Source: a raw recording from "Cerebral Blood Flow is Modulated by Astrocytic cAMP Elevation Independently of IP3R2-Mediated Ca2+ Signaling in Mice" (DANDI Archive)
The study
The authors ask whether a rise in cAMP in astrocytes, which wrap the brain's blood vessels, changes vessel diameter, and whether this needs calcium release through the IP3 receptor type 2. bPAC, a bacterial enzyme that makes cAMP under blue light, was expressed in mouse cortical astrocytes by AAV. Control mice and IP3R2 knockouts serve as comparisons.

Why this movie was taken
It is one of many recordings of astrocyte calcium around a blue-light pulse. Awake female bPAC mouse (C57BL/6j), 10 weeks; somatosensory cortex from above, one-photon macroscope. Left: fluorescence of a red astrocytic calcium indicator, brighter when calcium rises; vessels are dark, single cells are not resolved. Right: smoothed change from the first 14 s (mid-grey none, white brighter, black dimmer; -42.2% to +42.2%). Blue light is on from 14.2 to 15.2 s; the even flash then is light leaking into the camera. Excerpt of 450 of 1600 raw frames, 3 averaged per frame, about 0.6 s apart, 0 to 89.4 s. Motion and bleaching are not corrected; blood volume, movement and bleaching also change brightness. Scale not recorded; the view may be rotated or mirrored.

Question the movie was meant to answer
Does the astrocyte calcium signal change after the blue-light pulse in a bPAC mouse, and if so when, where and in which direction?

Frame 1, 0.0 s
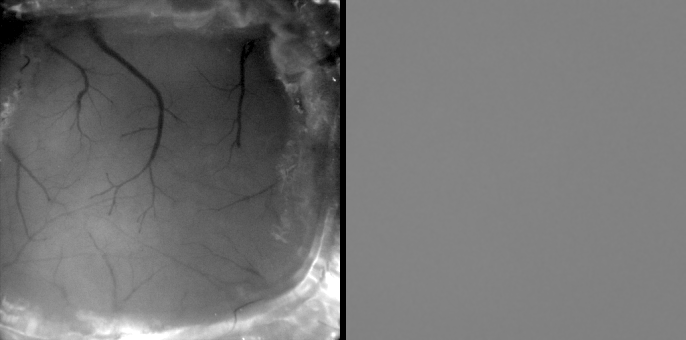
The cortex is at rest, with the blue-light pulse still about 14 s away. Astrocytes fill the tissue between the vessels with fine, overlapping processes, and their endfeet sheathe the vessels as they dive into the cortex. The red calcium indicator in these cells gives the diffuse glow, which pools many astrocytes through some depth. Branching surface vessels stand out dark because blood carries no indicator and haemoglobin absorbs light; arteries and veins cannot be told apart with confidence here.

In astrocytes generally, Gq-coupled receptors generate IP3, which releases calcium from the endoplasmic reticulum, largely through IP3R2. Here bPAC bypasses receptors and will make cAMP directly when lit. The test is whether that cAMP then raises or lowers astrocyte calcium, perhaps through PKA or Epac acting on stores or channels, and how quickly.

The change map is almost uniformly mid-grey, so bulk calcium sits close to its baseline average, with no wave or local surge. The glow is uneven across the cortex, but that may reflect viral expression, illumination or overlying tissue, so it does not map resting calcium. The bright, ragged margin is probably the edge of the window and bone, not responding cortex.

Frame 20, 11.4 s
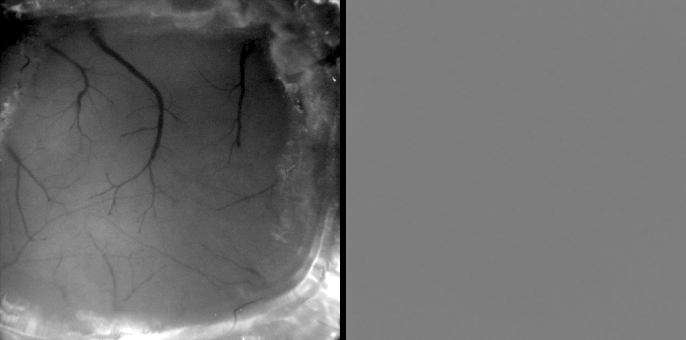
The astrocyte network stays quiet up to about 3 s before the blue pulse. The change map remains smooth and featureless, with no patch, wave or vessel-centred signal. In other awake-mouse work, startle or running releases noradrenaline, which acts on astrocytic α1 receptors and drives calcium surges in the cortex (PMC6981284, PMC7947346). Nothing of that size appears here, so this mouse probably had no strong startle or bout of running, although behaviour is not shown. Small, unsynchronised events in single processes could still be going on, since they would average out in this pooled signal.

The whole field drifts evenly within about 2% of baseline, lowest near 9 s, almost recovered by 10.2 s and about 1% low again now. Indicator bleaching would not recover within a second or two, so a small shared change in blood volume, brain position or excitation light is more likely, although a faint synchronous calcium change cannot be excluded. The surface vessels keep their course and width, so the baseline is steady enough for a sizeable response to stand out.

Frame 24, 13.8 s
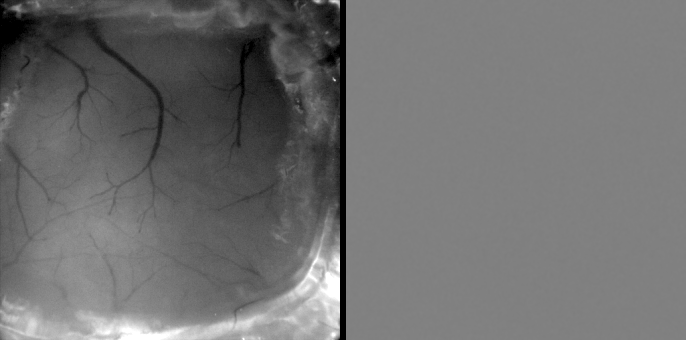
The astrocytes show no organised calcium response in the last seconds before the blue pulse, so this is the resting state against which bPAC will be tested. The change map stays featureless, with no focus, spreading front or signal following the vessels, and the surface vessels keep their course and apparent width.

The slight, even dimming at 11.4 s has since reversed to mid-grey or marginally above it, another shared fluctuation of the kind seen earlier. Uniform shifts of one or two percent thus occur without stimulation, and a later response must exceed them or have a clear spatial pattern. bPAC is known to have low activity in the dark, so cAMP production is probably still near its basal rate, though in some cells bPAC raises resting cAMP slightly (PMC8522238).

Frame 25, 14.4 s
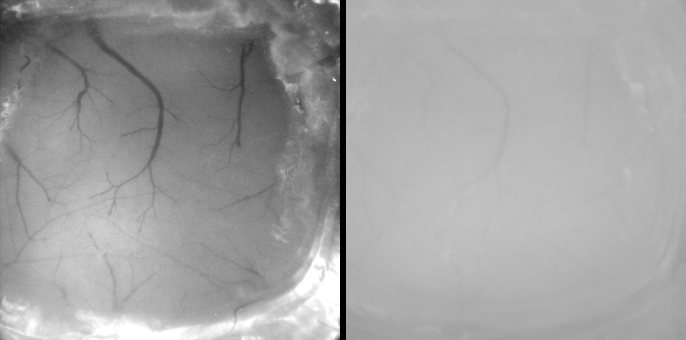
Blue light has now reached the cortex and should be switching on bPAC in the astrocytes. Its flavin-binding domain absorbs the light and activates the attached cyclase, which converts ATP to cAMP. In other work this activation takes well under a second and the enzyme stays active for some seconds after the light ends, so cAMP is probably just starting to build.

This frame cannot show whether astrocyte calcium has followed. The whole field, including the bony margin, jumps by roughly 20% in a single step, which fits light leakage rather than calcium spreading through cells. The larger surface vessels brighten less than the tissue around them, probably because haemoglobin absorbs blue light strongly; this is not evidence of lower calcium in their endfeet. The vessels show no obvious change in course or width, and any smooth muscle response would probably need longer. Calcium can be judged only once the light is off.

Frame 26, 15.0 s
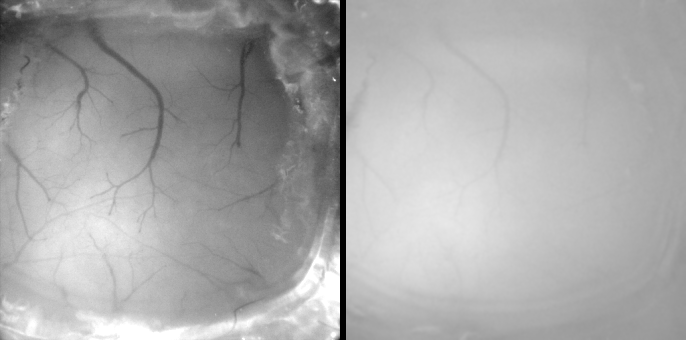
Astrocytes across the left of the cortex have probably begun to raise calcium within about a second of the pulse starting. Their signal climbs from about 18 to 20% to roughly 28 to 31% above baseline, while the opposite side stays near 20% and the bony margin dims. Steady or fading light leakage should not produce that divergence, so calcium can be judged partly even now, earlier than I expected. The lower left looks brightest, but part of that lead was already present in the leaked light, so it need not be ahead of the rest of the left side.

The rise is a smooth hill without a sharp front, as expected if many astrocytes respond together where bPAC expression or light dose is highest, rather than passing a wave from cell to cell. cAMP may be promoting calcium release or entry, but this frame cannot identify the route. Some red indicators also brighten directly under blue light, without calcium (PMC4846379), so persistence afterwards matters. Surface vessels stand out as less-brightened lines, with no clear change in width.

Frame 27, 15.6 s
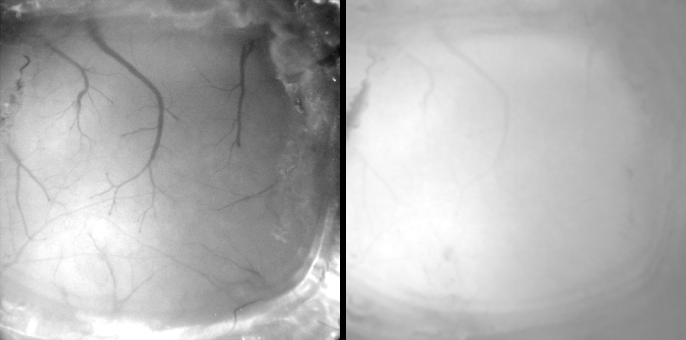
The astrocytes are now in a strong calcium rise that spans the exposed cortex after the blue light has gone off. Signal reaches about 39% above baseline across the left, upper and lower parts alike, and is still climbing there. On the opposite side it holds near 20%. That level was mostly leaked light a moment ago, and the leak has now ended, so astrocytes there must have brightened by about as much as the leak that was lost. The bony margin meanwhile falls to about 3 to 7%, and the bright area ends near the window's edge, which places the response in living cortex.

The left therefore responds about twice as strongly as the opposite side within a near-simultaneous rise, with no travelling front. This fits many astrocytes making cAMP together, with calcium entry or store release probably following. Because the change is a fraction of raw brightness, unsubtracted background light could exaggerate or shrink the regional difference. The rise after the light argues against simple photoactivation of the indicator, but does not exclude it. Surface vessels show no clear change in width.

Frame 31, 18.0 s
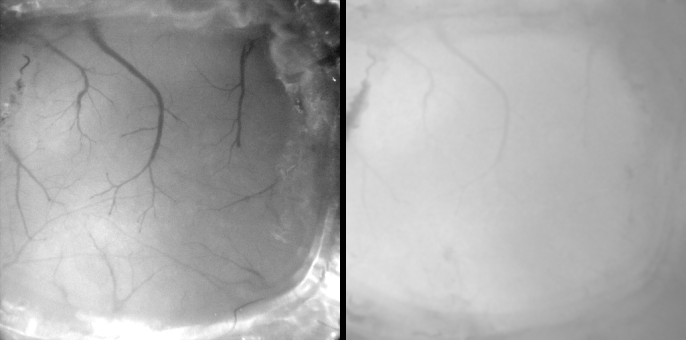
The astrocyte calcium rise peaks at about 16.2 to 16.8 s, roughly one second after the light ended, and the cells are already bringing it down. At the peak about 40% of the left half of the cortex exceeds the map's 42% ceiling, probably only by a few percent, while the opposite side reaches about 24%. By 18.0 s the signal has fallen to roughly 29 or 30% on the left and 17% on the opposite side. Every region turns over together and keeps about the same fraction of its own peak, near 70%, which supports a shared drive rather than a travelling wave. The upper left is now marginally the strongest area.

In other work bPAC activity decays in the dark over about ten seconds (PMC8522238), so calcium is probably falling while cAMP is still being made. Pumps returning calcium to stores or out of the cell, with release channels inactivating, could explain this. Arousal by the flash, through noradrenaline, could also give a brief cortex-wide surge. Surface vessels show no clear change in width.

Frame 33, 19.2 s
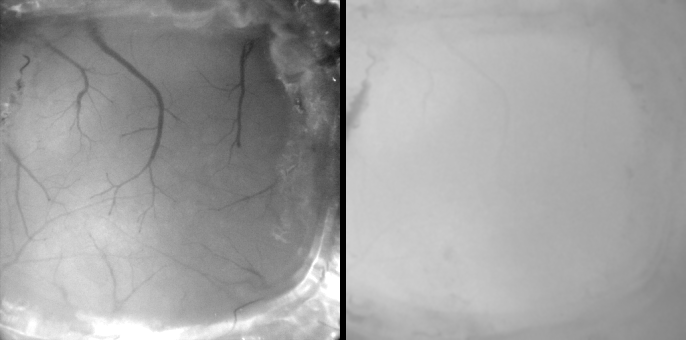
The astrocytes continue to bring calcium down together, about four seconds after the blue light ended, but they remain well above rest. Signal falls from roughly 29% to about 24% above baseline on the left of the cortex and from about 17% to 14% on the opposite side. The decline is smooth, with no receding front, and each region has lost a little under half of its own peak. Cells throughout the cortex thus seem to clear calcium at a similar relative rate, probably with pumps, although the indicator's off-rate and growing blood volume could also shape the fall.

The surface vessels, which had lagged the tissue as dark lines in the change map, now almost merge with it, and several fine branches disappear. Their contrast fades faster than the tissue signal itself. This could mean that vessels are losing blood volume, or that tissue around them is dimming more quickly. The raw view shows no clear change in width, so a diameter response cannot be claimed.

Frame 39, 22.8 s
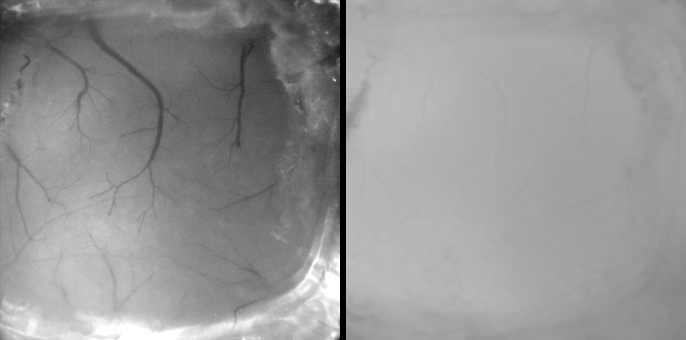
The astrocytes keep lowering calcium overall, but less steadily than just after the peak, and about 7.5 seconds after the light ended they are still clearly above rest. Signal falls from about 24% to 17 or 18% above baseline on the left of the cortex and from about 14% to 11% on the opposite side, so the regional difference narrows in proportion. The decline halts near 20 s and the signal even climbs by one to two percent by 22.2 s before dropping again. That small lift is weakest on the strongly responding left and largest near the window's edge, which does not suggest a second calcium release in the driven astrocytes.

The surface vessels gain paired light and dark edges near 21 s, almost vanish, then faintly return. That pattern fits a slight sideways shift, which the bony margin shares, so the whole head or the view moved. The vessel fading at 19.2 s is therefore weaker evidence for blood loss than I suggested. No lasting width change is visible.

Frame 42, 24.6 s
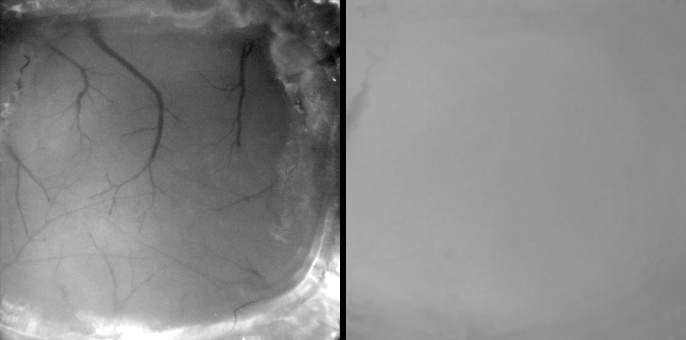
The astrocytes continue bringing calcium down across the whole cortex, about nine seconds after the light ended, and have not yet returned to rest. Signal falls from roughly 17 or 18% to 12% above baseline on the left and from about 11% to 7% on the opposite side, with no receding front. The regional difference keeps shrinking, from about six points to five, and every region holds slightly more than a quarter of its peak. Cells that were driven more strongly thus seem to have more calcium to clear but clear it at a similar relative rate; no extra entry or release on the left is required.

The fall is a little quicker than just before, but the bony margin dims too, so part of it is probably a shared shift in light, position or blood volume rather than faster pumping, ending the small lift of 22.2 s.

The surface vessels have now almost vanished from the change map, so they are changing in proportion to the tissue. With their width unchanged in the raw view, this gives no evidence of dilation or constriction.

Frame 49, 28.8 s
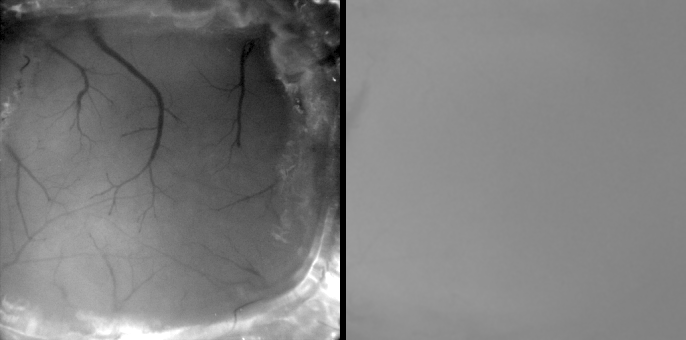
The astrocytes have brought calcium most of the way back to rest by about 13.5 seconds after the light ended. Signal falls from about 12% to 7% above baseline on the left of the cortex and from about 7% to roughly 3% on the opposite side. It changes little until about 26.4 s, then drops more quickly, but this unevenness is close to the shared flicker and need not mark a change in pumping.

The cortex on the weaker side now blends into the bony margin in the change map, whereas it stood out before. This shrinking contrast supports a real fall in the astrocyte signal, beyond any dimming shared by the whole field. The left keeps a lead of about four points, as expected if the more strongly driven cells simply had more calcium to clear.

No undershoot below baseline has appeared, and the surface vessels show no clear change in width.

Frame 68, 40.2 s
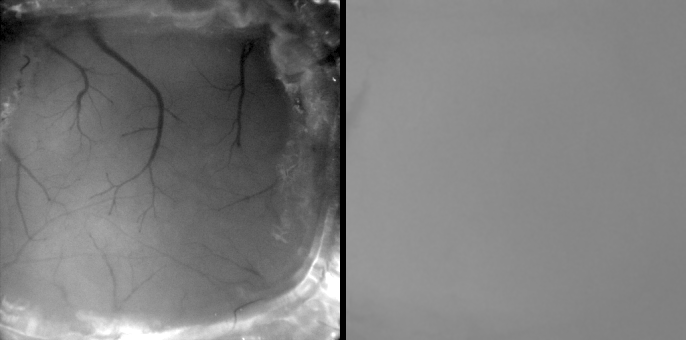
The astrocytes have stopped returning toward rest. Their signal averages about 7.5% above baseline on the left of the cortex and 3% on the opposite side over these 11 seconds, slightly higher near 34 s than at 28.8 s. On top of this level the whole field ripples by two or three points every two to three seconds. The bony margin carries a much smaller ripple in step, so part of it is shared light, breathing, blood or movement. No second surge, travelling wave or undershoot appears.

This plateau weakens my 28.8 s explanation, because cells simply clearing a larger calcium load should have kept falling. Slow calcium entry or release, perhaps sustained by remaining cAMP, could be balancing the pumps at a slightly raised level. Bleaching would tend to lower the signal, so it does not readily explain the offset. However, reduced blood absorption, a lasting effect of blue light on the indicator, or a shift in position or illumination could, so a calcium plateau is only one possibility. The surface vessels show no clear change in width.

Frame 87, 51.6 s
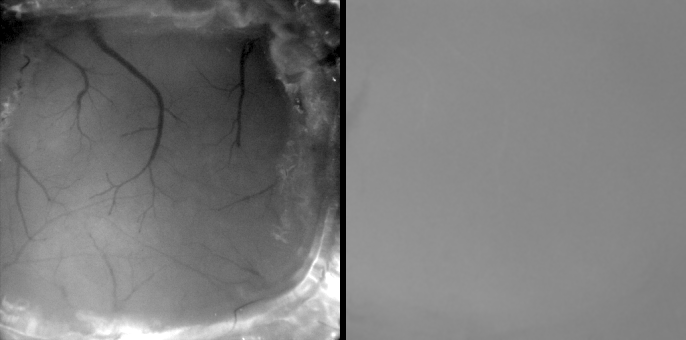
The astrocytes hold their raised signal until about 50 s and then begin to lose it. The level first climbs from about 5.5% at 44.4 s to 9 or 10% above baseline on the left of the cortex by 47 to 50 s, and from about 2% to 6% on the opposite side. It then drops to roughly 5% and 3% by 51.6 s. The climb is larger near the window's edge than in the strongly driven left and comes with a slight sideways shift near 48.6 s, so movement or blood volume probably contributes and a second bPAC-like surge is unlikely.

The large surface vessels become about one percent brighter than the tissue in the change map between about 47 and 50 s. This would fit a brief fall in blood volume, with less haemoglobin absorbing light, or the same small movement; the raw view shows no clear width change.

The drop at the end of the interval makes the steady calcium plateau I considered at 40.2 s less secure.

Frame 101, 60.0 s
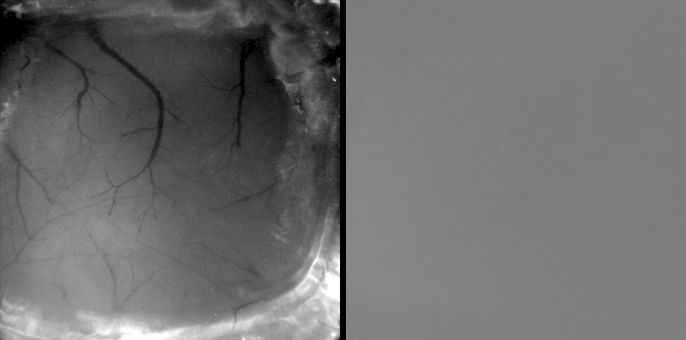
The astrocytes finish returning to about their resting calcium signal by 53.4 s, some 38 seconds after the blue light ended, and stay near it to 60.0 s. The last step is brisk: the left of the cortex falls from about 5% to 1% above baseline in under two seconds and the opposite side from about 3% to zero or just below. The left loses the most and the bony margin much less, the same pattern as the bPAC response, so much of this step is probably real loss of astrocyte signal. A lift of two to three points near 57.6 s comes and goes, and no second surge or wave appears.

The raised plateau I considered at 40.2 s was therefore not lasting. Fading cAMP, as phosphodiesterases degrade it, could have let pumps clear the last excess calcium, although such a quick end also fits a recovery of blood volume. Bleaching could hide a small remaining elevation. The slight dip below baseline on the weaker side is too small to call an undershoot.

The largest surface vessel stays faintly brighter than the tissue without a visible width change, so it gives no evidence of lasting constriction.

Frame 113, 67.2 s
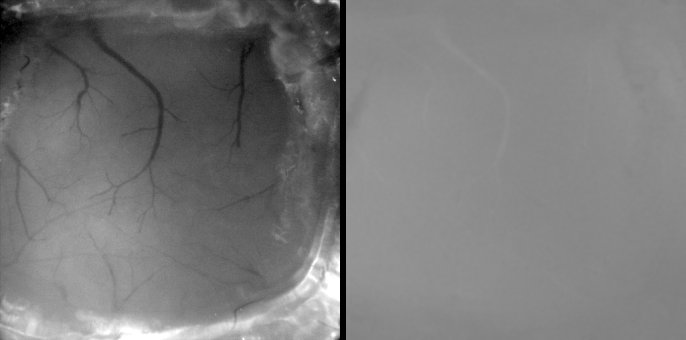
The astrocytes stay close to resting calcium until about 65.4 s, apart from a lift of about 2 to 3% near 62.4 s. The signal then climbs across the cortex within about two seconds, to roughly 5 or 6% above baseline on the left and 3% on the opposite side. This is larger than the pre-pulse fluctuations, and its cause is open. The largest surface vessel brightens about 1% more than the tissue, streaks appear along the right edge of the window, and the brain shifts very slightly sideways, so movement, perhaps with a reduction in blood volume, contributes. The dark streak at the left edge is weaker evidence, because it also stood out during the bPAC response; it seems to be a feature that brightens less than the cortex.

Movement with arousal could also release noradrenaline and raise astrocyte calcium, which would fit a lift spread across the whole cortex, but behaviour is not shown. The left's lead is small, unlike after the pulse. The vessel brightening resembles that at 47 to 50 s, so these late lifts may share a cause. The raw view reveals no clear vessel narrowing.

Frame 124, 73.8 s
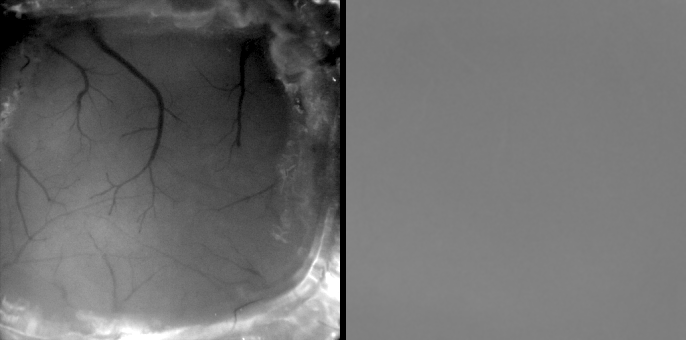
The astrocytes return to roughly their resting calcium signal after the late lift. The lift peaks at 67.8 s, about 8% above baseline on the left of the cortex and 6% on the opposite side, holds near 5% and 4% until about 70 s, then declines in uneven steps with a brief rebound at 72.0 s. By 73.8 s both sides are within about 1% of baseline. The last drop includes the bony margin, so it is partly a shared change in light or position, not a calcium undershoot.

The parts of the lift separate in time. The brain's small sideways shift is greatest at 67.8 s and has mostly relaxed by 69 s, and the largest vessel's extra brightness has weakened by then, yet the tissue stays bright until about 70 s. Neither a sideways movement nor a brief fall in blood volume easily explains the whole lift. The dark streak at the left edge fades with the tissue, as expected of a feature that simply does not brighten. A small, probably arousal-driven calcium rise over these seconds is therefore a good candidate, though a focus change cannot be excluded.

No second bPAC-like surge or lasting vessel narrowing is visible.

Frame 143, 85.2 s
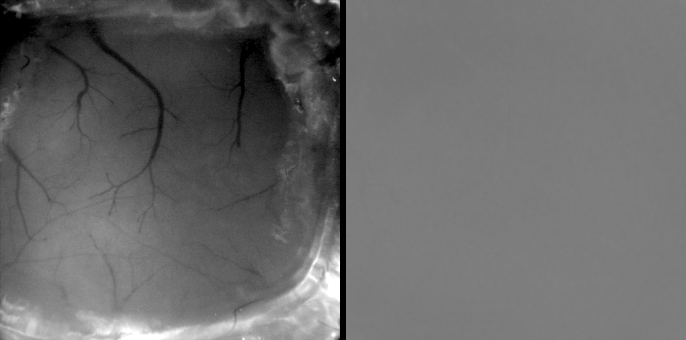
The astrocytes stay at about their resting calcium signal, 70 seconds after the blue light ended, with no second surge, wave or clear undershoot. The cortex sits one to three percent below baseline from about 74 to 80 s, lifts back to about 1% near 83 to 84 s and is 1 to 2% below again by 85.2 s. The rim of the window dips with it and briefly brightens at 82.8 s, so these are mostly shared changes, perhaps with slow bleaching underneath. The left no longer keeps its lead, so even the most strongly driven astrocytes have probably cleared their extra calcium, although bleaching could hide a remainder of a percent or two.

The largest surface vessel again brightens by about 1% relative to the tissue, near 76 to 77 s and from about 81 to 83 s, the first time with the cortex still below baseline. Its signal can therefore vary apart from the astrocytes' signal, so it need not have the same cause as the earlier tissue lifts. Slight loss of blood volume could explain it, and the vessel shows no clear change in width.

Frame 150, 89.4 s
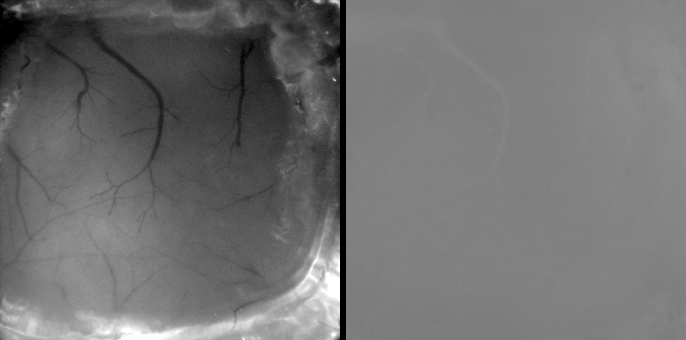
The astrocytes end the recording near resting calcium, with a late dip and recovery that do not look like another bPAC response. The cortex first sinks to 3 or 4% below baseline by about 87 s, with the window's rim sinking alongside, then rises by about four points to end just above baseline at 89.4 s. The largest surface vessel brightens as it does so. Streaks reappear near the right edge of the window, which brightens most, and the left cortex has no lead, unlike after the pulse. A shared change such as brain movement, focus or blood volume is the likeliest cause. The right-hand vessel's upper end looks slimmer than a few seconds earlier, but only returns to its usual width as its near-black surroundings brighten, so constriction is not established.

Overall, astrocyte calcium probably rose across the cortex within about a second of light onset, most strongly on the left, peaked near 16.2 to 16.8 s, fell to a low raised level by 28.8 s and returned close to rest by about 53 s. Attributing this to bPAC-made cAMP or IP3R2 release requires the control and knockout mice.

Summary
Cortical astrocytes surround the brain's vessels and can raise internal calcium by releasing it from stores or letting it in. Here bPAC should make cAMP inside them under blue light, so the test is whether calcium follows. Before the pulse the astrocytes were quiet, with only shared fluctuations of a percent or two. During the pulse (14.2 to 15.2 s) leaked light lifted the whole field, but by 15.0 s the left of the cortex was already climbing further. The rise spanned the exposed cortex by 15.6 s and peaked near 16.2 to 16.8 s, at about 42 to 46% on the left and 24% on the opposite side. Every region then fell by the same proportion, to half its peak by about 20 s and to 3 to 7% by 28.8 s. A raised tail lasted until about 50 s, then ended within a few seconds; the signal was near rest by 53 s. A later lift of up to 8% at 67.8 s, and a dip and recovery near 87 to 89 s, look unlike the bPAC response. No vessel width change was established.

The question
Largely answered for this mouse. The astrocyte calcium signal changes, and the direction is up. It probably begins within about a second of light onset and involves the whole exposed cortex, most strongly on the left, with no travelling front. The 15.0 and 15.6 s frames show the rise, 16.2 s the peak, 18.0 to 28.8 s the decline and 53.4 s the return to near rest; no clear undershoot follows. Leak hides the exact onset and the map's ceiling clips the peak slightly. In one control mouse given a 1 s pulse, the leak simply ended and the signal was back at its pre-pulse level by 15.6 s, although spontaneous surges of 10 to 18% showed that its indicator worked. Four other bPAC recordings, two of them from this mouse, rose and peaked at nearly the same time. This argues against the flash, arousal or a direct effect of blue light on the indicator as the main cause, and supports bPAC and so probably cAMP. One control is few, its light dose and indicator level may differ, and no IP3R2 knockout was compared, so the calcium source stays open.

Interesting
1. The left responds about twice as strongly as the opposite side, yet both decay in the same proportion. The left is also stronger in the four other bPAC recordings. Astrocytes there may get more blue light or make more bPAC, with similar calcium clearance everywhere; unsubtracted background light could also produce part of the gradient. The pattern is clear, its cause unknown. Map light dose, bPAC and indicator in the same tissue, and repeat pulses at several intensities.

2. Calcium turns down about one second after the light ends, although bPAC activity decays over about ten seconds in the dark in other work (PMC8522238), and leaves a raised tail until about 50 s. Release may inactivate while residual cAMP sustains some entry or release. The turnover is clear. The tail recurs, at different sizes, in the other bPAC recordings and not in the control, but blood volume could still contribute. Image a cAMP sensor with calcium, block phosphodiesterases, and include indicator-only mice.

3. The 67.8 s lift outlasts the tiny brain shift and the vessel brightening that begin with it. It could be an arousal-driven calcium rise, and the control mouse shows larger spontaneous surges without bPAC. The largest vessel also brightens near 47 to 50, 77, 81 to 83 and 89 s, sometimes with the tissue below baseline, which may be blood volume; my confidence in either cause is low. Motion-correct the recording, and track haemoglobin absorption, pupil and running, with and without light.

